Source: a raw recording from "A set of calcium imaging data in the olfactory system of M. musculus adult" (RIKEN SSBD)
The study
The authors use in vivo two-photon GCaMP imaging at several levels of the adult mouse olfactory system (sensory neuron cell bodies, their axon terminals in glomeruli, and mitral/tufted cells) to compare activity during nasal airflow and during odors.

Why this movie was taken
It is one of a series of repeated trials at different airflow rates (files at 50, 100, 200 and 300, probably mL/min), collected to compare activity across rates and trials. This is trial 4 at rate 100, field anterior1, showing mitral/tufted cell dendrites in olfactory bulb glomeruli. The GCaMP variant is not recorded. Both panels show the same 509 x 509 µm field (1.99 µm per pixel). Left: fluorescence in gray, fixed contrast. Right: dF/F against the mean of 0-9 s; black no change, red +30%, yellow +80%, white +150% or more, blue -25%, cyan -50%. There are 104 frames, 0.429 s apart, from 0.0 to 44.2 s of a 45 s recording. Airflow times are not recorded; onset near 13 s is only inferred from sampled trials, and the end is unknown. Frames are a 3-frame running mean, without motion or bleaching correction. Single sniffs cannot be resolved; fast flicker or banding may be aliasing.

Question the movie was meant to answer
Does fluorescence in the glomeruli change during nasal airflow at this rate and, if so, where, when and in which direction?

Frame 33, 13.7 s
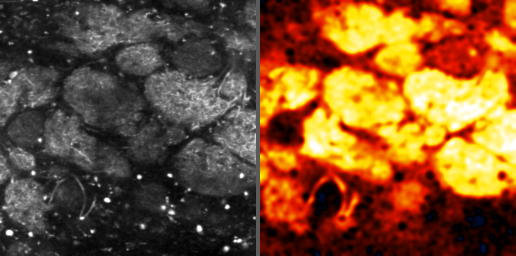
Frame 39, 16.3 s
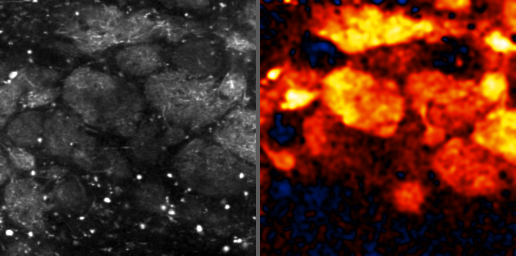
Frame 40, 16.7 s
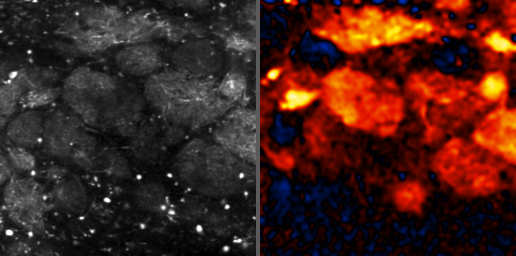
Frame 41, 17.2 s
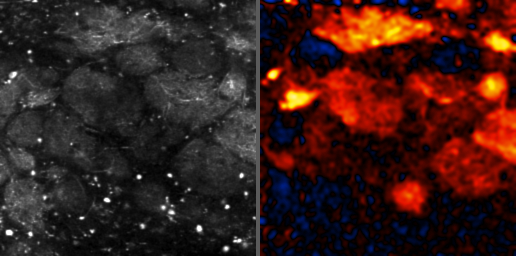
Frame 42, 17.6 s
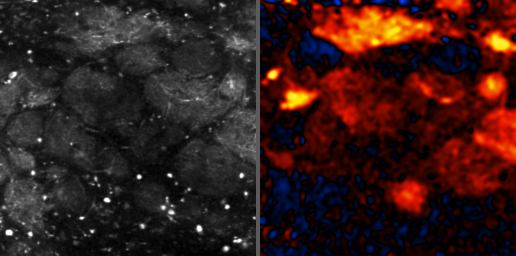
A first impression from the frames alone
The oval glomerulus reverses sign, from strong onset excitation to a deficit confined to its borders. Frames: it rises about 75% at 13.7 s, reaches baseline by 18.0 s, lies about 6% low by 20.2 s, stays 4-6% low until the collapse and recovers by 26.2 s. The deficit fills the glomerulus while its neighbour above stays strongly excited. Notes: it recurs at this rate but not in the single trial at 300, where the glomerulus stays excited. Inference: sensory adaptation below the resting drive, or delayed inhibition overtaking excitation. In other work mitral/tufted suppression usually matched reduced glutamate input [PMC8059884]. The sign of the late response may therefore depend on flow rate.

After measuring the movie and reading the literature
Weak airflow: one glomerulus excited, then below rest
In one field of one mouse, weak air through the nose made one olfactory bulb glomerulus light up for about four seconds and then sit about 7% below rest in all five weak-flow recordings, whereas it stayed excited in the two recordings (one each) with stronger air.

The cause cannot be tested here: sensory terminals, glutamate and breathing were not recorded, and rates 50, 200 and 300 have one opened trial each, in one field of one mouse. What can be tested is the event itself, and it holds.

When weak air begins to flow, most glomeruli in this field of mitral/tufted dendrites brighten together. The oval glomerulus joins in strongly, falls through its resting level after about four seconds, and stays slightly dim until after the field's response collapses. In the main movie it crosses zero at 18.0 s and averages -7.0% late, outside its sham range of -3.9 to +1.0%. The deficit fills the glomerulus and stops at its edge. It appears in five of five low-flow movies (one label unverified), while at 200 and 300 the late signal is +27% and +58%.

Processing did not create it: gamma, registration, baseline choice and clipping leave the low-flow values between -5.0 and -9.2%. The three-frame mean blurs onset by about a second but cannot produce a five-second plateau. Bright spots argue against focus shift, though they are individually noisy.

The oval is not alone. Three of 14 regions, all in one row, lie below their sham range in all five low-flow movies, but only the oval and, at 300 alone, the round one turn clearly positive with stronger flow. One glomerulus at bottom left does the opposite, falling to about -10% at 200 and 300, so I withdrew it as a control.

At 50 the adjacent regions are between -0.2 and +5.7%, yet the deficit is as deep as at 100; at 300, where neighbours are most active, the oval is excited. Inhibition from visible neighbours is therefore unlikely, on one trial each; unseen sources remain possible. I favour loss of resting drive (about 50%), because published dual-colour imaging found mitral/tufted suppression nearly always with falling glutamate. Inhibition within the glomerulus fits nearly as well. The oppositely tuned glomerulus, and fluctuations that did not consistently quieten, count against a simple silencing rule.

The nearest opened paper shows mitral/tufted glomeruli that switch from suppressed to excited as odour concentration rises. Flow rate is known to change mitral firing in rats. What is left as new is the same kind of switch for steady airflow, appearing late, after a common strong onset. The probable source paper was not available and may plot these data. Decisive tests are repeats at all rates, matching terminal recordings, and glutamate imaging with and without GABA block.

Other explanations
(1) Inhibition within the glomerulus (feedforward, periglomerular), about 27%. For: needs no active neighbour; a model gives decrease-then-increase responses this way (PMC11908152). Against: such suppression without a glutamate drop was rare in vivo (PMC8059884). These movies cannot separate it from loss of drive.
(2) Lateral inhibition, about 10%. For: at 100 the deficit coincides with neighbour excitation and recovers after their collapse; unseen glomeruli or slow inhibition could contribute; one of the 14 regions remains at +71% at 50. Against: at 50 (1 trial) the four adjacent regions are at -0.2 to +5.7% and the deficit is as deep; at 300 (1 trial) neighbours are most active and the oval is excited.
(3) Fixed undershoot after a calcium transient, about 8%. Against: at 50, the one rate where it can be compared, two regions with larger peaks (+339 and +251% against +212%) show no lasting trough (2 of 2 regions, 1 trial), and the oval trough is flat for 5-6 s. For: brief dips follow the collapse, to -9.3 and -10.7% in the oval at 200 and 300, though drift-prone sham windows there reach -7.7%; the large glomerulus dips to -6% at 25.3 s in the main movie.
(4) Focus, motion, bleaching, blood or processing artefact, about 5%. Against: stable bright spots, recovery, glomerular edge, robustness checks. Blood absorption was not tested.

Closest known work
Nearest, opened: PMC11908152, two-photon mitral/tufted glomeruli in awake mice; 92 glomeruli suppressed at a lower odour concentration and excited at higher, others the reverse; the model assigns decrease-then-increase to periglomerular cells. Same: sign set by stimulus strength, mixed types in one field. Differs: odour concentration, not airflow, and not a reversal in time after strong excitation. Left as new: steady airflow rate, with a common strong onset and a rate-dependent late sign.
Opened: PMC8059884, biphasic glutamate responses in 3.5% of glomerulus-odour pairs, suppression paired with reduced glutamate, inhaled clean air sometimes lowering glutamate; no graded steady flow.
Opened: PMC3027679, rat mitral/tufted units; deodorised flow rate changes spontaneous firing (24 Hz low, 41 Hz basal) and patterns; respiration-modulated flow, no lasting below-rest glomerular plateau in the passages read.
Opened: PMC4672005, adaptation acts like lowering odour concentration in mitral/tufted spiking.
Not opened: PMC4585128 (opening only), habituation reflects reduced peripheral input.

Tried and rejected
Artefacts tested: registration on and off, display units against linearised, four baselines, clipping, sham windows, linear drift, bright spots, repeated frames. Rejected: uniqueness of the oval (round and flat glomeruli do it too); halo from bright neighbours as the cause (deficit persists at 50); inhibition scaling with visible neighbours. Withdrawn: the small bottom-left glomerulus as an inactive control. Not conclusive: reduced fluctuation as a sign of silencing; post-stimulus undershoot at 200 and 300 in the oval. Not tested: blood absorption, breathing, 200_4.

